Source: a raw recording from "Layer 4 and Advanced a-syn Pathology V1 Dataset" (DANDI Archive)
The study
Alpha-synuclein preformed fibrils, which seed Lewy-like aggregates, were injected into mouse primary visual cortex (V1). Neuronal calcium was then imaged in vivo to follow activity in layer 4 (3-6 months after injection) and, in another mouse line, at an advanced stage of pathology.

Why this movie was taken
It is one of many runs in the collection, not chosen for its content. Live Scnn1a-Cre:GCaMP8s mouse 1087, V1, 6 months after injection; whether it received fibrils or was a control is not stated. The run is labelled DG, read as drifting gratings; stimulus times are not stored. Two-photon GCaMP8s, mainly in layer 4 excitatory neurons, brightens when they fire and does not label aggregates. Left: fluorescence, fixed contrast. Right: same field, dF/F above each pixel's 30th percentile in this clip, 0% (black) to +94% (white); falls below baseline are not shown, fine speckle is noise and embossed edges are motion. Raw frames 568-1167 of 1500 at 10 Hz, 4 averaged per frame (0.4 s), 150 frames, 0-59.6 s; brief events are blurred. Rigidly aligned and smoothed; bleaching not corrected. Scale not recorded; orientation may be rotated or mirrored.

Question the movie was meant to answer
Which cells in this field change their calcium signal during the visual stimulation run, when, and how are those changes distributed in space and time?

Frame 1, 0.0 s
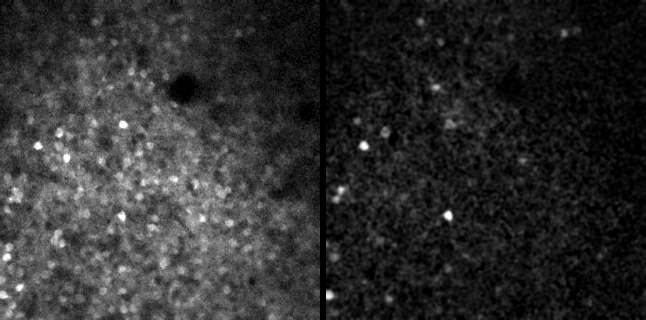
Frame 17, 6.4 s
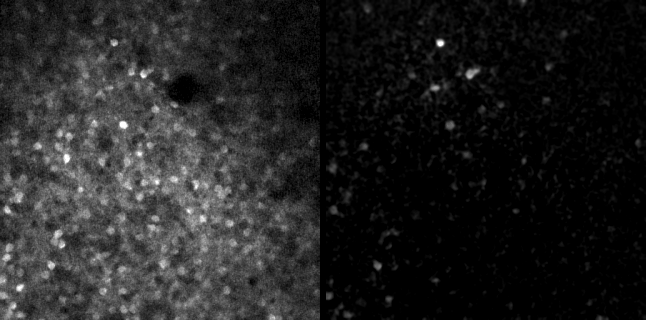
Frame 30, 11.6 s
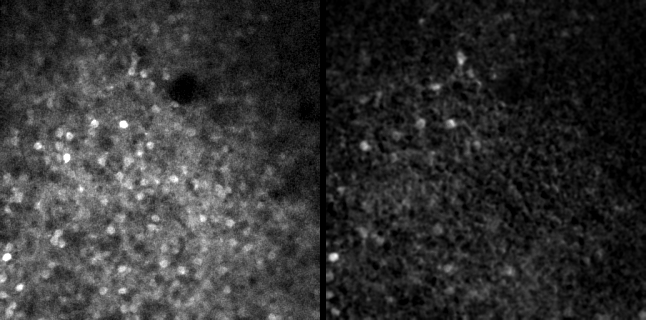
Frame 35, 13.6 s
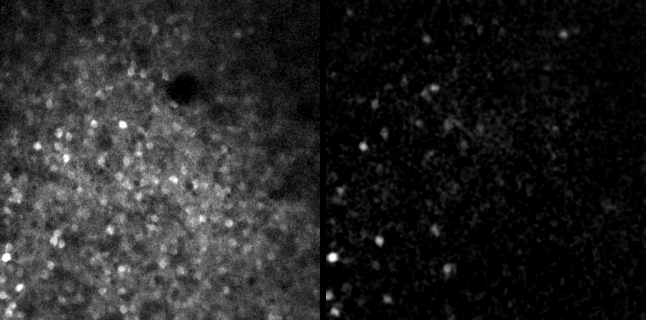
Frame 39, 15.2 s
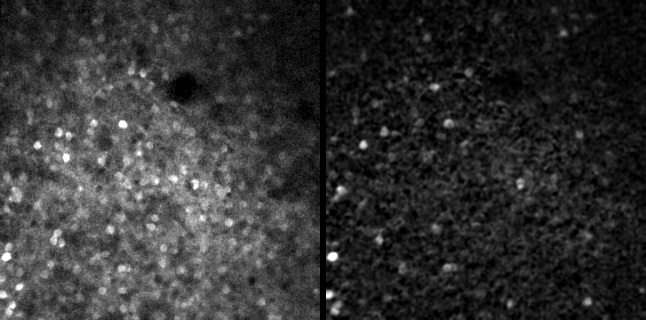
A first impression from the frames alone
Two successive sets of active neurons seem to recur in the same order about 32 s later. Seen: at 0.0-1.6 s the central soma is strongly raised, then the touching low-field pair, an edge cell, corner cells and a soma low near the corner. At 32.0-34.0 s the central soma fires again, followed by somata at matching positions for all of these. At 6.4 s the vessel-end soma, the vessel-side soma with its flattened companion, and a low-field neuron are raised; somata at the same positions are raised again at 38.8 s. The notes linked only the central cell across this interval. Inference: a returning stimulus is one explanation, since an ordered gratings block could replay the same tuned cells at a fixed lag; spontaneous ensemble reactivation is another. The match is by eye, some members also fire at other times, and later sets (for example 18.4 against 50.4 s) do not clearly match, so a strict period is not shown.

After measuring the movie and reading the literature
Visual-cortex activity pattern weakly returns every 32 seconds
A weak echo of the activity pattern returns 32 seconds later in all five visual-stimulus recordings examined (clearly in four) but not reliably in the one recording without a stimulus, most likely because a fixed list of about eight 4-second stimuli was replayed; the claim that whole groups of cells repeat in the same order did not hold up.

The reader saw cells active at the start of this layer 4 recording light up again, in the same order, about 32 s later, and suspected a returning stimulus or ensemble replay. The decisive test, alignment to stimulus times, cannot be run: none are stored.

The ordered-set claim fails. Across 214 cells, the order of peak times is not conserved, and shared membership is at chance (6 cells against 6.2 expected; 3 against 3.8). The 6 s set does not return as a pattern (70th of 101 lags).

Single cells are better. The central soma reaches 0.79 and then 0.75 dF/F, and about nine of the eleven cells I matched to the reader's list rise on both passes. Other bright cells do not.

What remains is a weak, graded return. After slow drift is removed, similarity at 32.0 s is 0.072 against 0.031 by chance (cluster-shift p 0.002). It does not depend on the named cells or on brightness flicker, but it weakens to z 2.7 without the first 3.2 s.

One movie would not convince, because the spontaneous run deviates as strongly at another lag. The other recordings carry the case. All five grating runs, from three mice, have a sharp 4 s rhythm and excess similarity at 32 s, clearly in four and weakly in one. In the four held-out runs 32.0 s is jointly the top lag (p 0.00065), with 28 and 40 s below chance. The one spontaneous run lacks the 4 s rhythm and, with the main filter, the 32 s excess; with the shortest filter it does rank high at 32 s, so the control is not perfectly clean.

Other results went against me. Folding into whole 4 s trials gave a significant repeat in only one of five grating runs, and I could not recover a common stimulus order across runs. The 4 s phase was unsteady in some other runs.

The data shown were four-frame averages, filtered and cut to 60 s. Averaging blurs brief events and may hide order within a trial; it would not create a cell-specific 32 s repeat shared by three mice. High-pass filtering shapes short lags, but shifted-cell nulls built from the same filtered traces include that effect.

The likeliest cause, inferred and not seen, is a fixed block of eight 4 s stimuli replayed every 32 s (about 82%). Simulated shuffled blocks give a plateau rather than a peak at eight slots. Spontaneous replay at one lag in three mice is improbable.

Eight-direction blocks in Scnn1a layer 4 cells are published (PMC6971207). What is left is a practical by-product, the probable stimulus clock of these files (a check gives none). Nothing here bears on synuclein pathology.

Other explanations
Chance match of frequently active cells in this particular movie, about 12%. For: set overlap at chance, 6 s set 70/101, much of the excess in the first 4 s; the spontaneous control reaches z 5.3 at another lag (25.6 s), so z 4.9 in one movie is not decisive. Against: lag fixed by the reader beforehand and found in held-out movies (p 0.00065); persists without the named cells. Chance probably explains part of the hand-picked membership in any case.
Spontaneous replay of an ordered ensemble, about 3%. For: cells also fire between passes. Against: the same lag in three mice; order not conserved. Only one spontaneous movie, from another mouse and age, was available.
Imaging or processing artefact, about 3%. For: frame brightness varies by about 5%, with a 0.783 Hz component in the main movie whose multiples nearly coincide with 32 s; several other DG movies have global 4 s flicker. Against: regression and notch leave rank 1; main has no global 4 s flicker (0.11 of median power); no consecutive duplicate frames.

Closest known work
Nearest opened: PMC6971207 (passages). Same: Scnn1a-Cre layer 4 excitatory cells in mouse V1, eight grating directions repeated in blocks, tuned calcium responses. Differs: 3 s grating plus 5 s grey, pseudo-random order, one-photon endoscope, no fibrils, no lag analysis. Left as new: only the recovered timing (4 s step, 32 s cycle) of these files, not biology.
PMC8376248 (opened, passages): recurring evoked and spontaneous ensembles; layer 2/3, one direction at random intervals, no fixed lag.
PMC8643497 (opened, stimulus words gave no match) and PMC11785254 (opened, passages): cortical dysfunction after fibril seeding; no grating result found.
PMC8397750 (abstract only): trial-variable V1 responses to repeated movies.
PMC7092962 (abstract only): grating responsiveness by depth down to layer 4.

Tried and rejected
Undetrended similarity: slow drift dominates, nothing at 32 s. Whole-trial folding at the raw-file boundary: p 0.97 main, 0.037, 0.32, 0.115, 0.16 in the other DG movies; boundary-dependent and insensitive, but it counts against. Slot-matrix alignment across movies: inconsistent. Population order and thresholded set overlap: not supported. Independent-cell shift null: too liberal (spontaneous z 5.3 at another lag), so cluster shifts and movies as units were used. Robustness to filter length: 32 s stays top two in main, falls to rank 3-4 in rec_16238784 with the longest filter, and is 2-4 in rec_16238804.

